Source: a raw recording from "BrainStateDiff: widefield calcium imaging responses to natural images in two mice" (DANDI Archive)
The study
Two three-month-old mice viewed 78 natural images, 80 trials each, during widefield calcium imaging. The data were released for modelling single-trial responses to images together with the ongoing activity before them.

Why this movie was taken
It is one of many routine recordings, made from six randomly chosen trials of the male mouse. Brightness reports change in population calcium signal from each trial's pre-image baseline: brighter is more, darker less. The linear scale runs from -0.022 (black) to +0.088 (white), so baseline is a dark grey. Left: a single trial. Right: mean of 7 other trials of the same image, same field and scale. Frames are 24 ms apart; each trial has 20 frames before the image and 8 from its onset. Images appear at 0.48, 1.15, 1.82, 2.50, 3.17 and 3.84 s (nos. 5, 25, 58, 67, 65, 47); cuts fall at 0.67, 1.34, 2.02, 2.69 and 3.36 s. Jumps at cuts are not biology, and trials are not in recording order. Brain area, indicator, spatial scale and orientation are not stated; single cells are not resolved. Clips are preprocessed, and only about 0.19 s follows each onset.

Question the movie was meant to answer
Does the calcium signal change before or after each image appears, where and how soon, and how does a single trial compare with the mean of other trials?

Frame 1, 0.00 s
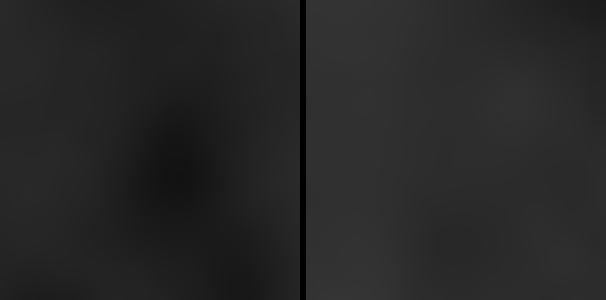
The system is a sheet of mouse brain tissue, probably cortex that includes visual areas, in which each point pools the calcium signal of many neurons. When neurons fire, calcium enters through voltage-gated channels and binds the indicator; as firing falls, pumps and buffers clear it, so the signal is a delayed, smoothed readout of spiking and probably of activity in dendrites and axons too. In other work, an image drives visual cortex through retina and thalamus within tens of milliseconds, and that input lands on activity that is already fluctuating with arousal, movement and recurrent cortical drive. The experiment asks how this prior state shapes the response to each image.

No image is due for 0.48 s, so this is ongoing activity. In the single trial the population sits slightly below its own pre-image average, with a broad central trough, which suggests local firing was lower here than it will be later in the baseline. The mean of seven other trials lies closer to baseline and is nearly uniform, as expected if spontaneous fluctuations are not locked to the image and partly cancel. A blood-volume change could also contribute to the trough, and one frame cannot separate the two.

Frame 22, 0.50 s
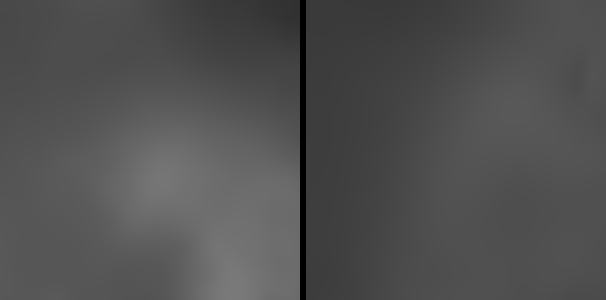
The population moves from below to clearly above its pre-image average, and most of this climb comes before the image. In the single trial the early central trough fills by about 0.24 s, nearly the whole field is at or above baseline by 0.34 s, and the rise steepens after about 0.41 s. By 0.50 s the former trough is among the most active places, at roughly +0.03, with another strong patch near one edge, while one far corner stays near baseline.

The climb is not smooth. The whole field brightens and dims together at about 12-13 Hz, by 0.006-0.008 from peak to trough. So uniform and fast a ripple is probably the heartbeat changing blood volume or tissue position rather than firing, and it is weaker in the mean, as expected if it is not locked to the image.

The image has been on for only about 24 ms, too short for retina and thalamus to have driven much cortical calcium signal. The slower rise therefore probably reflects ongoing recurrent drive or a change in arousal, with calcium entering faster than it is cleared.

The mean of the other trials also climbs before onset, more weakly and with a different pattern, so the drift is not purely random between trials. Anticipation of a regular sequence, a lingering effect of the previous image, or temporal smoothing in preprocessing could each contribute. Any image response must now be judged against this rising background.

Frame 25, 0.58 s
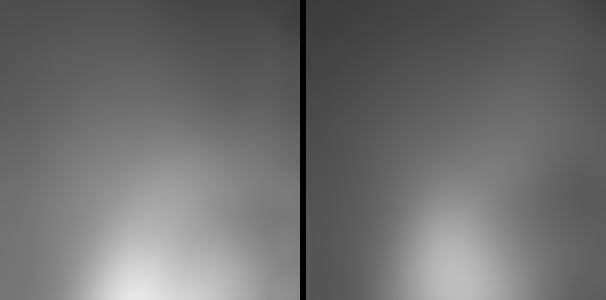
The image now drives a cortical response that stands apart from the earlier drift. In the single trial the field dips slightly at 0.53 s, a dip that fits the trough of the 12-13 Hz field-wide ripple, probably the heartbeat, so it need not mean that firing paused. A focus then appears at one edge by 0.55 s, about 70 ms after onset, and climbs to about +0.075 by 0.58 s. It grows from tissue that was less active at 0.50 s, beside the earlier edge patch, which itself climbs to about +0.055.

The mean of the other trials rises in nearly the same place, faintly by 0.53 s and to about +0.06 by 0.58 s, so this component is locked to the image. The delay fits retina-to-thalamus input making visual cortical neurons fire and admit calcium; blood-volume changes driven by activity are usually slower. The focus is probably in a visual area.

Away from the focus, the tissue rises slightly in both, by less than 0.01 by now. The single trial's broader brightness there is therefore mostly the ongoing activity it brought to the image, with no clear sign of a larger evoked spread.

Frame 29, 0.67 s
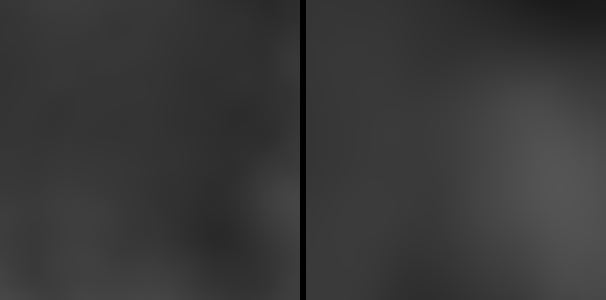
The evoked response is still building in the single trial but already turns over in the mean. In the single trial the focus climbs to the top of the scale by 0.62-0.65 s, so its true peak is hidden, while the shoulder beside it holds near +0.055; local calcium entry still outpaces clearance at the focus. In the mean, the focus peaks near 0.60 s, about 120 ms after onset, at roughly +0.06, and slips to about +0.05 by 0.65 s. Meanwhile activity extends inward from the edge as an oblique band, suggesting that neighbouring populations are recruited later, probably through local or inter-areal connections. The mean's decline probably reflects falling input, adaptation or inhibition. The larger single-trial response may ride on its raised prior state, but one trial cannot prove that.

At 0.67 s a different trial begins. Its population lies near baseline, while its comparison mean keeps a weak raised patch and a depressed corner, so averaging seven trials does not cancel all ongoing activity.

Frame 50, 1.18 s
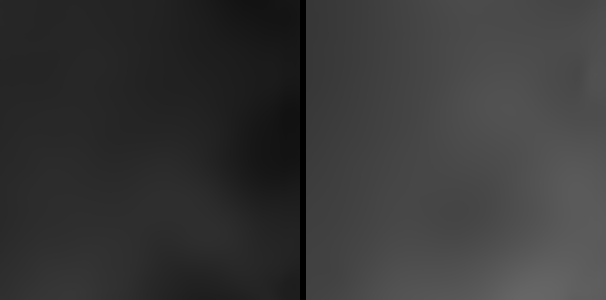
The population is fluctuating spontaneously, and in this trial it meets the image with its responsive edge near baseline and one flank low. Activity sinks below baseline across the centre and toward one side by 0.91 s (about -0.01), then rebounds by 1.01 s into a broad band with a focus near +0.025. It fades to a small patch by 1.10 s. At 1.13-1.15 s the responsive edge sits just above baseline; the dip to below baseline almost everywhere at 1.18 s is partly the brief field-wide ripple that probably comes from the heartbeat. The flank opposite that edge's focus is the exception, near -0.012. The larger, localised swings are more likely bursts and lulls of recurrent firing than blood-volume changes, though preprocessing may shape them. In other work, awake mouse visual cortex shows spontaneous bouts near 5 Hz (PMC12894671); one cycle here cannot establish that.

The mean instead dips to about -0.012 at 1.01 s, then recovers by 1.10 s and reaches up to +0.02 at 1.18 s. Only about 24 ms after onset, this is probably mostly pre-image activity. Both means so far have climbed before onset, but this trial did not, so any shared pre-image drift is not obligatory.

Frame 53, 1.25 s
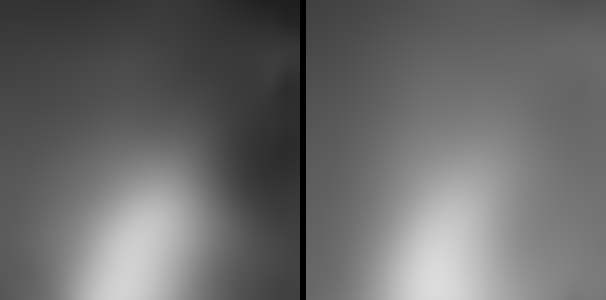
The image drives a fast, localised response in both the single trial and the mean. The populations along one edge are already rising at 1.20 s, about 50 ms after onset, and reach roughly +0.065 by 1.25 s. The mean rises at a similar place and time to about +0.07, so the response is locked to the image. Thalamic input probably makes these visual neurons fire together, with calcium entering faster than it is cleared.

The focus climbs by about 0.065-0.07 in the single trial and slightly less in the mean, from starting levels near 0 and +0.01. The two started within about 0.01 of each other at the edge, so their similar gains say little about how prior state shapes the drive.

In the single trial the active zone is a short oblique band from its first appearance, whereas in the mean it starts at the edge and lengthens inward by 1.25 s. In the single trial, tissue on one flank rises only weakly and stays near or below baseline so far, suggesting spatially selective or later input there.

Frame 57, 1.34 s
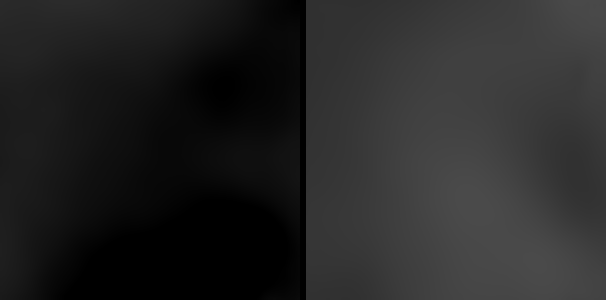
The image response peaks and begins to subside while activity moves inward. The mean peaks at 1.27 s, about 120 ms after onset as for the first image, at roughly +0.08. The single trial peaks one frame later near +0.085, just within the scale, then drops to about +0.077 by 1.32 s. Clearance now outpaces calcium entry at the focus, probably as thalamic input wanes and adaptation or inhibition sets in.

The inner end of the band stays active as the edge fades, and its peak shifts inward in both single trial and mean. The weak flank also climbs to about +0.015, so it was late rather than silent. Cortical connections or slower inputs could explain the spread.

At 1.34 s a new trial starts deeply below its own baseline, at or under the scale's floor near the responsive edge, while its mean lies near baseline. This low start is probably ongoing state, though a blood-volume contribution is possible.

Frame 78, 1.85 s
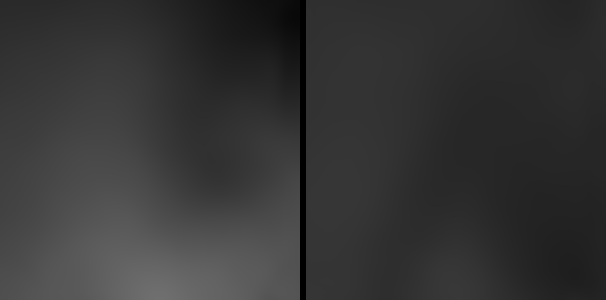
Spontaneous activity carries this population from a deep low to a raised state before the image. The single trial stays below baseline almost everywhere until 1.51 s. A patch at the corner farthest from the usual responsive edge rises briefly to about +0.02 by 1.56 s and is fading by 1.58 s. At 1.63 s inner tissue and tissue near the responsive edge rise together, to about +0.01 to +0.015, so activity does not simply travel from the corner to the edge. The activity then sweeps outward over one flank, reaching about +0.025 by 1.73 s, and settles along the responsive edge, at nearly +0.03 by 1.80 s, while the corner falls to about -0.018 by 1.85 s. This shift from flank to edge could be a travelling wave of recurrent firing, but the near-simultaneous start at 1.63 s fits separate sources at least as well. A field-wide ripple near 12 Hz, probably the heartbeat, sharpens some of these steps.

At 1.85 s, about 24 ms after onset, the edge already sits near +0.025, too early to credit to the image. The mean starts with a raised corner near +0.015 until about 1.42 s, then stays within about 0.01 of baseline and lies slightly below it by 1.85 s, so this large swing is mostly specific to the trial and shared anticipation is not evident for this image.

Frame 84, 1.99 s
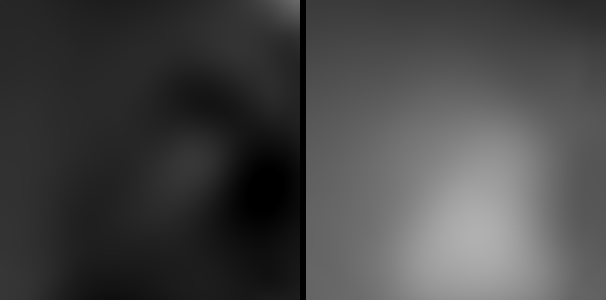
The image evokes a full response in the mean of the other trials, but in the single trial only a brief one that collapses. The mean's edge focus begins rising by 1.87 s, about 50 ms after onset, and peaks near +0.06 at 1.92-1.94 s. It then shifts inward and is still near +0.05 at 1.99 s, repeating the spread seen with earlier images.

The single trial gains only about 0.02 on its raised start, peaking near +0.04 at 1.90 s, then falls below baseline at the edge by 1.99 s. A faint inner patch outlasts the edge, while one flank sinks to the scale's floor and the far corner rises without a match in the mean.

Firing probably fell sharply at the edge: the image may have arrived as spontaneous activity was turning toward a lull, with inhibition or adaptation limiting the drive. Loss of the whole signal within about 0.1 s is, however, faster than the 0.14-0.28 s half-decays reported for fast GCaMPs in fly visual neurons (PMC10060165). Preprocessing, or an overlapping negative swing, therefore probably adds to the fall. This response, small despite a raised start, argues against a simple rule that a raised prior state enlarges the response.

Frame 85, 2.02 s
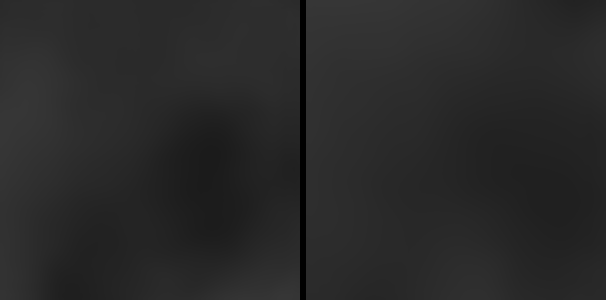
A different trial begins here, so the evoked response at 1.99 s did not decay into this state; how its calcium cleared goes unseen. The new population starts mildly low. The single trial lies about 0.005 below its own baseline over much of the field and near -0.011 in a trough over the inner part of the usually responsive zone, while tissue on the far side sits close to baseline. Local firing is probably somewhat weaker here than it will be, on average, later in the pre-image period, though a small blood-volume change could look the same.

The mean of the other trials is also slightly low, reaching about -0.009 in tissue that partly overlaps the single trial's trough. This overlap hints at a shared early dip, perhaps a leftover from the preceding image or slow drift, but chance alignment across seven trials remains possible. Unlike the deep start at 1.34 s, this one is modest.

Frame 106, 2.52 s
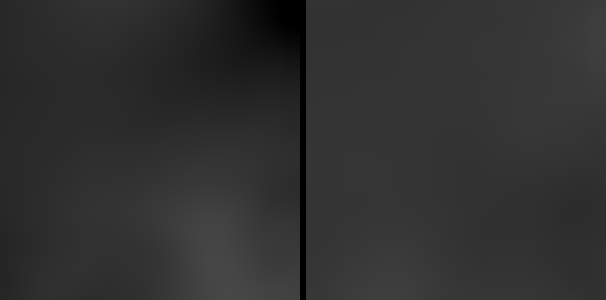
The population drifts spontaneously through low and high states and meets this image split between the two. In the single trial, the early trough shifts across the field until about 2.18 s. The inner tissue where it began then rises to about +0.012 by 2.26 s, and activity appears further toward the opposite side by 2.35 s before weakening. A low followed by a high along a similar route suggests a travelling wave of recurrent firing, though separate sources switching on in turn would look alike.

One corner meanwhile falls from near baseline at 2.35 s to about -0.016 at 2.45 s and the scale's floor at 2.52 s. This fall began before the image, so it is ongoing activity, probably a local lull in firing; a preprocessing contribution is possible.

The mean's initial dip has mostly gone by 2.11 s, and it then stays within about 0.006 of baseline. Shared anticipation therefore again looks weak. At about 24 ms after onset, no evoked response is evident.

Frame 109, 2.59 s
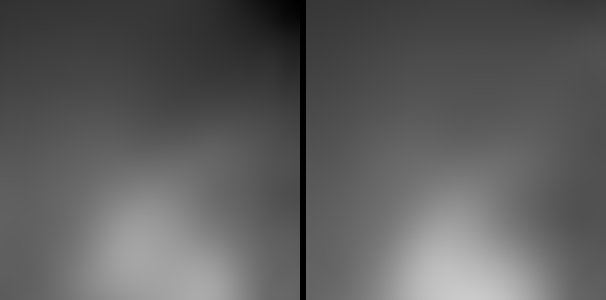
The image now drives visual cortex in both the single trial and the mean, and the response begins at about the same time in each. Populations along the usual responsive edge rise by 2.54 s, about 50 ms after onset, to roughly +0.02, which again fits synchronous firing driven by thalamic input.

The two then diverge. The mean keeps climbing, to about +0.065 by 2.59 s, while the single trial slows and reaches only about +0.05. Its activity splits into an edge focus, where tissue was already slightly raised at 2.52 s, and an inner focus that was near baseline; the mean has one broad edge focus. Uneven local excitability probably shapes this pattern, although averaging could blur separate foci.

Much of the surrounding tissue also rises by about 0.01-0.02 in both, so part of this spread is image-locked, perhaps through cortical connections or shared optical blur. The far corner stays near the scale's floor in the single trial, so its pre-image lull persists alongside the evoked response.

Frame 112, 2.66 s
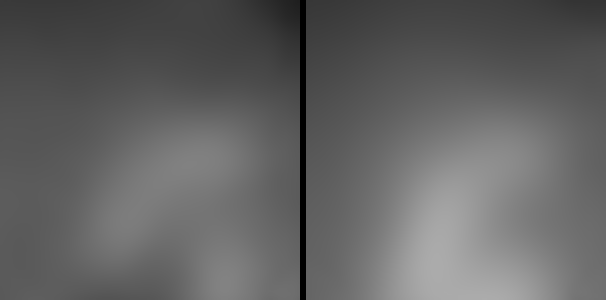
The image response peaks and subsides while activity moves inward along an arc. The mean peaks at 2.62 s, again about 120 ms after onset, near +0.074, then falls to about +0.052 by 2.66 s. The single trial levels off near +0.05 at 2.59-2.62 s and drops to about +0.033, most of it in the last 24 ms. Firing has probably fallen as thalamic input wanes and inhibition or adaptation sets in; preprocessing may sharpen so fast a fall.

In both, the inner arm rises as far as 2.64 s, reaching roughly +0.04, and fades less than the edge. This image-locked spread probably reflects delayed recruitment through cortical connections, though slower direct input is possible. The mean's edge focus now also splits into two limbs, so my suggestion that uneven excitability shaped the single trial's split is weakened; the image or area layout may set it.

The far corner recovers to about -0.012, so its lull is lifting.

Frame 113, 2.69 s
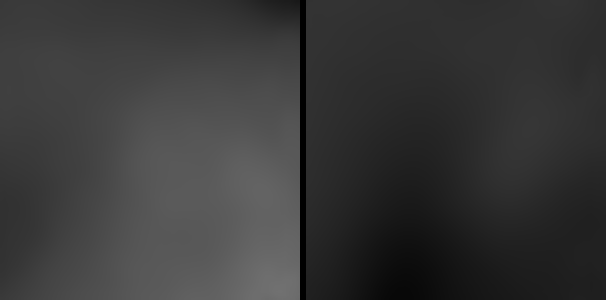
A different trial begins here, so the fall from the evoked response is not calcium clearance. This population starts above its own pre-image average across much of the field: about +0.015 in the inner tissue and near +0.026 at one end of the usual responsive edge. Because each trial is measured against its own baseline, neurons here were probably firing more now than they will on average later in that period. One flank sits slightly low, and the far corner is near -0.014; the previous trial was also low there, so this corner may be especially variable or affected by preprocessing at the field margin.

The mean does the opposite, with a trough near -0.018 in the responsive zone, the deepest starting low of any mean so far. This strengthens the idea of a leftover from the preceding image, such as adaptation or suppression, but a few extreme trials could also produce it, and the raised single trial shows it is not obligatory.

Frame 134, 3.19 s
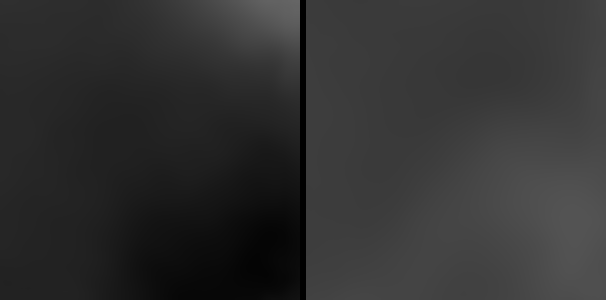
Spontaneous activity carries this population from a raised state to a deep low, so the image arrives during a lull. The single trial holds near +0.015 in the inner tissue until about 2.81 s, then drops to about -0.007 by 2.93 s and -0.015 by 3.02 s. The deepest low then settles at one end of the responsive edge, at the floor by 3.12 s and barely recovering by 3.19 s. Recurrent firing has probably waned across most of the field, so calcium clearance outpaces entry; blood volume may add to this slower fall.

The far corner swings more steeply. It jumps to about +0.02 at 2.81 s, is already falling at 2.86 s, reaches about -0.016 at 3.02 s together with the rest of the field, and then parts from it, climbing to about +0.03 by 3.17 s while the responsive edge stays low. Its peaks are about 0.35 s apart, a cycle near 3 Hz, but field-margin preprocessing remains possible.

The mean's trough has largely filled by 2.74 s, so any leftover suppression was brief. The mean then climbs to about +0.013 near the responsive edge, mostly before onset, reopening the possibility of weak shared anticipation for some images.

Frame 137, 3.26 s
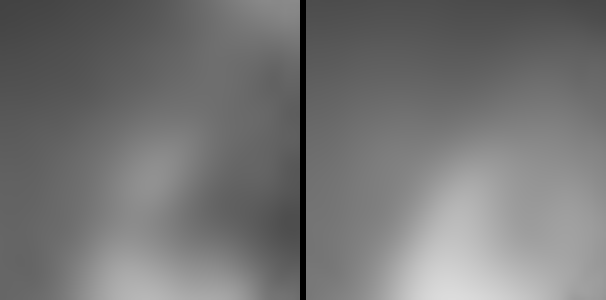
The image drives visual cortex strongly even though it arrives in a deep lull. In the single trial, populations at the responsive edge begin to rise by 3.22 s, about 50 ms after onset, and an inner focus follows by 3.24 s. By 3.26 s the edge has climbed from about -0.018 to +0.05, a gain of about 0.07. The mean gains slightly less, from about +0.008 to +0.07. Here the low state shifts the starting point more than it weakens the drive; thalamic input probably makes enough neurons fire together to overcome the lull, though one trial cannot establish a rule.

The edge splits weakly into two foci in the single trial but not in the mean, so local excitability or the lull may shape it. The tissue that had been lowest lags, reaching only about +0.01, whereas the mean is clearly active there.

The far corner also climbs, to nearly +0.04, without a match in the mean, so its activity is probably still largely ongoing.

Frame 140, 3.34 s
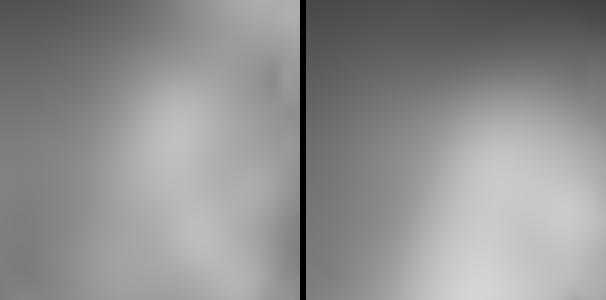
The image response peaks at the responsive edge and hands over to inner tissue, while the population as a whole leaves its lull. The mean's edge peaks at 3.29 s, again about 120 ms after onset, near +0.084, then falls to about +0.068. The single trial's edge also peaks around 3.29 s, at only about +0.06, and fades to just below +0.05. Firing there has probably dropped as thalamic input wanes and inhibition or adaptation sets in.

The single trial's inner focus keeps climbing, from about +0.038 to +0.06, and moves further inward. The lagging tissue climbs from about +0.01 to +0.045, though its outermost part remains lower; the mean is near +0.063 there. The edge foci have merged by 3.31 s, so the split was transient, and the lull probably delayed recruitment rather than blocked it.

The far corner climbs to about +0.05 while the mean there levels off near +0.012, so the excess over the mean suggests that ongoing recurrent activity, perhaps a rebound from the lull, adds to the evoked drive.

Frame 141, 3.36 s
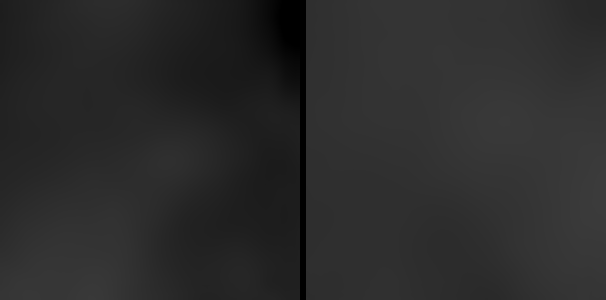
A different trial begins here, so the drop from the evoked response is not calcium clearance, and the inner tissue's later response goes unseen. This population starts moderately low: the single trial lies about 0.008 below its own pre-image average over much of the field, including most of the usual responsive edge, while an inner patch and one flank sit closer to baseline. Firing is probably weaker here than it will be, on average, later in the pre-image period, although a small blood-volume change could look the same.

The far corner is at the scale's floor, much lower than its surroundings. It has swung widely in several unrelated trials, so unusual local variability or a field-margin preprocessing effect now seems more likely than a single passing lull.

The mean stays within about 0.006 of baseline, with only a faint dip near the responsive edge. A strong leftover from the preceding image, suggested by the deep trough at 2.69 s, is therefore not general.

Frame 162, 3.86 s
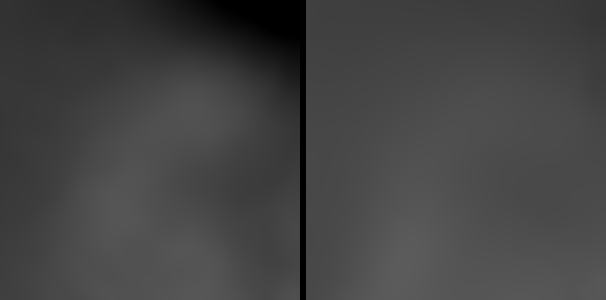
Spontaneous activity carries this population from a low to a moderately raised state before the image. In the single trial, an arc of inner tissue deepens to about -0.02 by 3.46-3.48 s. The low shifts toward the responsive edge and weakens by 3.53 s, and nearly the whole field is above baseline by 3.60 s, at about +0.01. Recurrent firing has probably resumed broadly. Activity then concentrates in roughly the arc that had been lowest, reaching about +0.015 by 3.77 s and holding near +0.012 at 3.86 s, so these populations may be strongly coupled and swing together.

The far corner climbs to about +0.02 at 3.77 s and then plunges to the floor by 3.86 s, a fall of at least 0.04 in about 0.1 s, too fast and local for slow blood-volume change. A local lull or field-margin preprocessing could explain it.

The mean dips to about -0.01 on one side by 3.65-3.70 s, then climbs to about +0.015 by 3.79 s, before onset. Most of this climb, about +0.007 across the field, comes in one 24 ms step, so a pulse-like ripple may add to it, but the raised level then persists. Four of six means have now climbed before the image; shared anticipation, temporal smoothing or timing-locked carry-over remain possible. At about 24 ms after onset, no evoked focus is evident.

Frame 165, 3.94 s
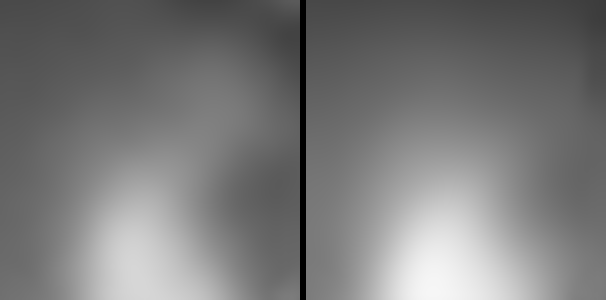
The image now drives visual cortex strongly in both the single trial and the mean. Populations along the usual responsive edge begin rising together by 3.89 s, about 50 ms after onset, and climb steeply by 3.91 s, again consistent with thalamic input making many neurons fire and admit calcium at once.

The single trial then slows, reaching about +0.07, while the mean continues to about +0.084. Their gains are roughly 0.055 and 0.07, so the moderately raised start did not enlarge this response. Inhibition or adaptation may be limiting firing earlier in this trial.

The single trial's inner arc, already raised before onset, climbs to about +0.03, above the mean in its innermost part, so its ongoing activity probably adds to the evoked input. One flank rises only weakly.

The far corner stays at or near the floor until 3.91 s, then jumps by about 0.035 or more in 24 ms, while the mean there changes little. So abrupt a change favours field-margin preprocessing over local firing, though neither is excluded.

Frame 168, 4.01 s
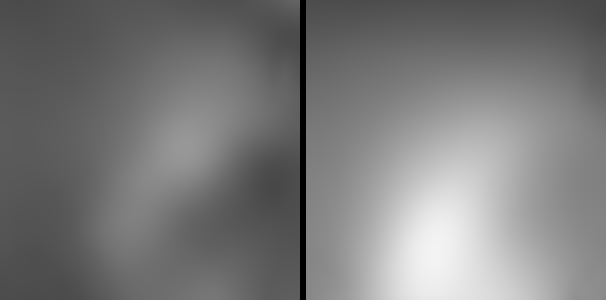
The evoked response collapses early in the single trial while it is still strong in the mean, and activity again moves inward in both. The single trial's edge has already turned over from about +0.07 at 3.94 s, falling to about +0.04 by 3.98 s and +0.025 now. The mean reaches the scale's ceiling at 3.96-3.98 s, about 120-145 ms after onset, so its exact peak is hidden, and it is still near +0.08.

The single trial's inner arc climbs to about +0.045 by 3.98 s and largely holds, so it outlasts the edge, probably through delayed cortical recruitment. Both flanks sink to about +0.015 while they rise in the mean, suggesting a broad drop in firing, perhaps from inhibition or a spontaneous lull, though preprocessing may sharpen it.

This is the second early collapse from a raised start, after 1.99 s. But the first trial was raised and sustained, and the trial that met its image near baseline had also lost much of its edge response by 2.66 s, so prior level alone does not explain short responses. Across all six images, response onset near 50 ms in the means is consistent; amplitude, duration and spread vary by trial.

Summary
Each point in this tissue, probably mouse visual cortex and its neighbours, pools calcium from many neurons: firing admits calcium, then pumps and buffers clear it. Recurrent firing, arousal and movement probably keep this signal moving without an image. The single trials showed such swings: a climb before 0.48 s, a burst and fade at 1.01-1.18 s, a shift of activity from flank to edge at 1.63-1.85 s and a deep lull by 3.19 s. A smaller field-wide ripple near 12 Hz (0.006-0.009 from peak to trough) runs through every single trial; it is probably the heartbeat, not firing.

Each image then added a fast drive, probably through retina and thalamus. Populations along the same edge began rising about 50 ms after onset; means peaked near 120 ms (the sixth at the scale's ceiling), and activity extended inward. The first trial also reached the ceiling (0.62-0.65 s). One trial starting near baseline and one starting low rose by about 0.07 (1.25, 3.26 s), whereas two starting raised collapsed early (1.99, 4.01 s) and one starting at baseline lost about half its edge response by 2.66 s. Waning input, adaptation or inhibition probably ended the edge peaks, but the fastest fall (1.90-1.99 s) outpaces usual indicator decay, so preprocessing may sharpen it. Full recovery was never shown, because each trial was cut about 0.19 s after onset.

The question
Yes, the signal changes both before and after images. Before onset, single trials swing widely and locally, while means mostly stay closer to baseline (0.00, 2.52 s). Afterwards, all six trials and means rise at the same edge within about 50-70 ms, then inward (1.25, 3.26, 4.01 s). Single trials share the mean's place and nearly its onset but differ in amplitude, duration and spread: similar at 1.25 s, patchy at 3.26 s, already collapsing at 4.01 s. The movie answers where and how soon clearly for this field. It answers how prior state matters only partly, because each image has one single trial, levels are relative to each trial's own baseline, and late responses are missing.

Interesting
1. Two of three raised starts gave short responses here, but this does not generalise. Over 36 single trials in six recordings of two mice, the pre-image level predicted neither gain (rank correlation -0.19, p = 0.27) nor the late fall (0.04, p = 0.81). In this mouse alone, raised starts tended to gain less (-0.45, p = 0.06, 18 trials). Test: sort all 80 trials per image by pre-image level and slope, alongside pupil and running data.

2. Activity moved inward as the edge faded, in trials and means (1.34, 2.66, 4.01 s). This could be cortical spread or slower direct input. I am fairly sure of the sequence, since the peak also moved inward for most images in other recordings of this mouse, but not of the cause. Test: map area borders, silence the edge region, and check raw data for smoothing.

3. Four of six means climbed before onset (0.48, 1.15, 3.17, 3.84 s). In another recording of this mouse, all six 31-trial means were also raised just before onset, by 0.002-0.010, whereas the other mouse's 31-trial means stayed within 0.003 of zero. So the climb is probably real in this animal. Anticipation, carry-over or temporal filtering could cause it; filtering alone should not differ between mice if both were processed alike. Test: randomise intervals, omit images, and reprocess without temporal smoothing.

